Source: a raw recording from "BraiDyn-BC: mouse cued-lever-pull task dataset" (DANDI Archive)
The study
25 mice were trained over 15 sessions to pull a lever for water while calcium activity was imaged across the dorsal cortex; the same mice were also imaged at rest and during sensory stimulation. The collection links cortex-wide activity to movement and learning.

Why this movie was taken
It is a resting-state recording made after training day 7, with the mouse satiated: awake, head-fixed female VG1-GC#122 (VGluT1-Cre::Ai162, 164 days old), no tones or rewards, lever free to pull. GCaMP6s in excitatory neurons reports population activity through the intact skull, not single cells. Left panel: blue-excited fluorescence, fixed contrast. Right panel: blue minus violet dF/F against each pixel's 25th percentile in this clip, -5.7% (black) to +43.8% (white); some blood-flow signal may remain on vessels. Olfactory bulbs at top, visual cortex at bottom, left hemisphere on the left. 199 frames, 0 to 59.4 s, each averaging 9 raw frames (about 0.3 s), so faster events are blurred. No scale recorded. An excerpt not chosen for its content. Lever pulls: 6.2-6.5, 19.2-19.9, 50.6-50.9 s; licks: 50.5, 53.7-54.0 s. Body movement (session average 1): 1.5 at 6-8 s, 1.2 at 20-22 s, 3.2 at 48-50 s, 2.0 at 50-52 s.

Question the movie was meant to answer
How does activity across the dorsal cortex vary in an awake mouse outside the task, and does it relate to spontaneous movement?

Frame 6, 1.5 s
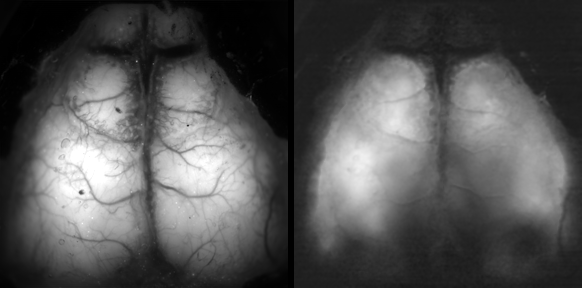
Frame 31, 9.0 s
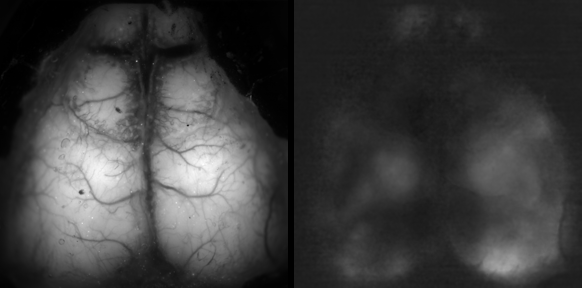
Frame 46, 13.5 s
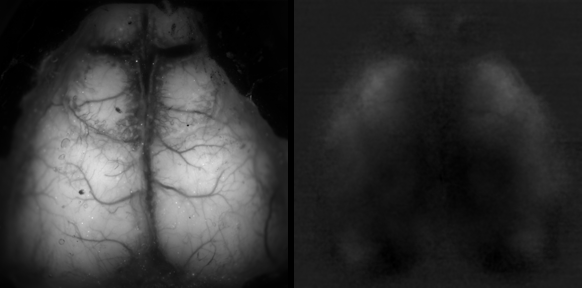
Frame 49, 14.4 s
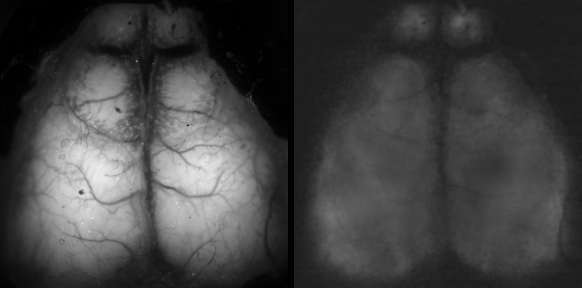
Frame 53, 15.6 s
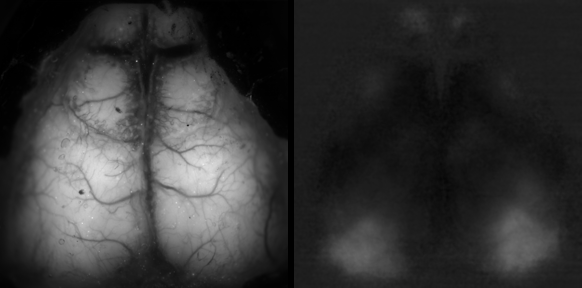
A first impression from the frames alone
Repeated brief bilateral volleys in a resting mouse, all while body movement is below average. Seen: fifteen steep bilateral GCaMP6s rises in 59 s (e.g. 1.5, 13.8, 24.0, 30.3, 38.1, 55.5 s). Each usually rises within 0.3-0.6 s and is gone within about 1 s, often followed by near-silence. None has a logged pull or lick, and all fall in below-average movement bins. Known: large, brief bilateral events occur in some GCaMP6 transgenic lines, and synchronised population activity also occurs in quiet waking. Inference: these are either interictal-like events or an unusually strong quiet-waking state. The first would affect how rest data from this line are used; the second would be a cortex-wide state worth mapping. Visual cortex often joins, which fits the usual interictal-like pattern poorly.

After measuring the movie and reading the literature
Brief cortex-wide flashes in quiet, resting mice
In all three resting mice we looked at, most of both brain hemispheres brightened for about half a second again and again, less often during movement; this may be an abnormal event known from related sensor-carrying mice, which the dataset's authors say they did not find, or a normal drowsy-like state, and these films cannot tell which.

The cause of these events is untested: no ECoG, pupil, face video or 30 Hz data were available, and the authors say their animals lack aberrant events of this kind. What follows is first what is seen.

In one minute of rest this VGluT1-Cre::Ai162 mouse produced 15 volleys. In all 15 both hemispheres brightened together, in 14 at least half of the rise came within one 0.3 s frame, and half-widths were 0.4-0.9 s. They are calcium signals: uncorrected blue rises as much as the corrected signal, the olfactory bulbs stay nearly flat, and the image hardly moves. Frame averaging, baseline division and excerpting cannot create them, although a 60 s excerpt may misstate their rate.

They differ from the movement bout at 48-50 s, which lasts over 4 s, centres on somatosensory and visual cortex and lights the olfactory bulbs. They are not generally bigger than it: only 7 of 15 exceed its peak.

Volleys recur in all four rest movies (15, 12, 13 and 3; three mice) and in one of two task movies (4 and 0). Planted volleys are recovered in 62-91% of trials. Of 47, 6 fall in above-average movement bins against 12.3 expected (p about 0.01). That holds across thresholds but is p=0.051 without the main movie, and on day 1 the same mouse had 4 of 12 in such bins. So they are fewer with movement, not confined to stillness.

Two explanations are nearly level. The first, about 50%, is the epileptiform activity known from other GCaMP6 lines: brief, bilateral, mainly antero-lateral, similar rate. The front rises more than visual cortex in 34 of 47 volleys. Against it, maps vary widely, VG125 amplitudes are graded, 14 of 47 volleys do not exceed ordinary activity, two movies lack frontal bias, and Emx1-Cre;Ai162 mice were reported unaffected. The second, about 44%, is a synchronised quiet or drowsy state. It predicts varied maps, suppression by movement and a dip afterwards. The dip is real but small in three of four rest movies and absent in the task movie.

The nearest opened paper, Steinmetz 2017, tested other lines. What is new is narrow: similar-looking events in three of three resting VGluT1-Cre::Ai162 mice, where the source paper reports none. I could not see its Fig. S2, which may use other sessions or a criterion these events fail, nor read Daigle 2018.

The events matter for users either way: their windows hold 25-63% of cortex-mean variance in the four rest movies. The next step is the published prominence-width test at 30 Hz on every rest session, against the pupil and face video the dataset already holds.

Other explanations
1. Normal synchronised quiet-waking or drowsy state (slow-wave-like bursts). About 0.44, practically level with the leading reading. For: fewer in movement bins (6/47 against 12.3), a dip afterwards in three of four rest movies beyond shifted-time chance, varied maps, graded amplitudes in VG125; such bursts are cited for awake rest. Against: a separated frontal cluster in VG122 (main and day 1), volleys in 4/12 above-average bins on day 1, no dip in the VG122 task movie.

2. Brief movements the load sensor or log missed (whisk, twitch, blink). About 0.05. Not excluded, because movement is binned at 2 s and no face video is shown. Against: logged movement activity in the main movie is slow, has a different map and lights the olfactory bulbs.

3. Optical, haemodynamic, motion or display artefact. About 0.01. Averaging of nine frames can blur and lower an event but not create one; baseline division is fixed per pixel; the rise is in the uncorrected blue image too, so subtraction did not create it.

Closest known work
Nearest: PMC5604087 (opened), Steinmetz 2017. Same: brief, large, bilateral, mainly antero-lateral widefield events at a similar rate. Differs: other lines (Ai162 not among those tested in 2017), LFP confirmation, stereotyped shape, events well above other activity. Left as new: similar-looking, less stereotyped events in 3/3 resting VGluT1-Cre::Ai162 mice, fewer in movement bins, in a dataset stated to lack them.

PMC9722264 (opened): Emx1-Cre;Ai162 without epileptiform activity but with survival problems; wide-field slow-wave state under anaesthesia. Supports the rival.

PMC12307678 (opened): source; reports absence.

PMC8060029 (opened by keyword): names Emx1-GCaMP6f mice as the notable case.

PMC11603655 (keyword read, no match): uninformative.

PMC9876570, PMC7096182 (not opened): ripple-linked cortical activity; leads only.

Daigle 2018, PMC6086366 (could not be opened): key unread source on Ai162.

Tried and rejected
- Lamp flash, motion, saturation, repeated frames, violet origin: rejected.
- 'All during below-average movement' as evidence from the main movie alone: rejected. The pooled effect survives thresholds of 10-20% but is borderline without the main movie (p=0.051), and comes from 3 mice.
- My earlier statement that amplitudes are 1-1.6 times the movement response: withdrawn; only 7/15 in the main movie exceed it.
- 'Near-silence afterwards': narrowed to a small dip, absent in the task movie.
- 'Lower activity when moving': wrong for volley-free frames (11.4% moving, 2.7% still).
- Not testable here: propagation and true width (0.3 s frames); session-long rates (60 s excerpts of 10-30 min sessions, so rates may be unrepresentative); rest versus task.

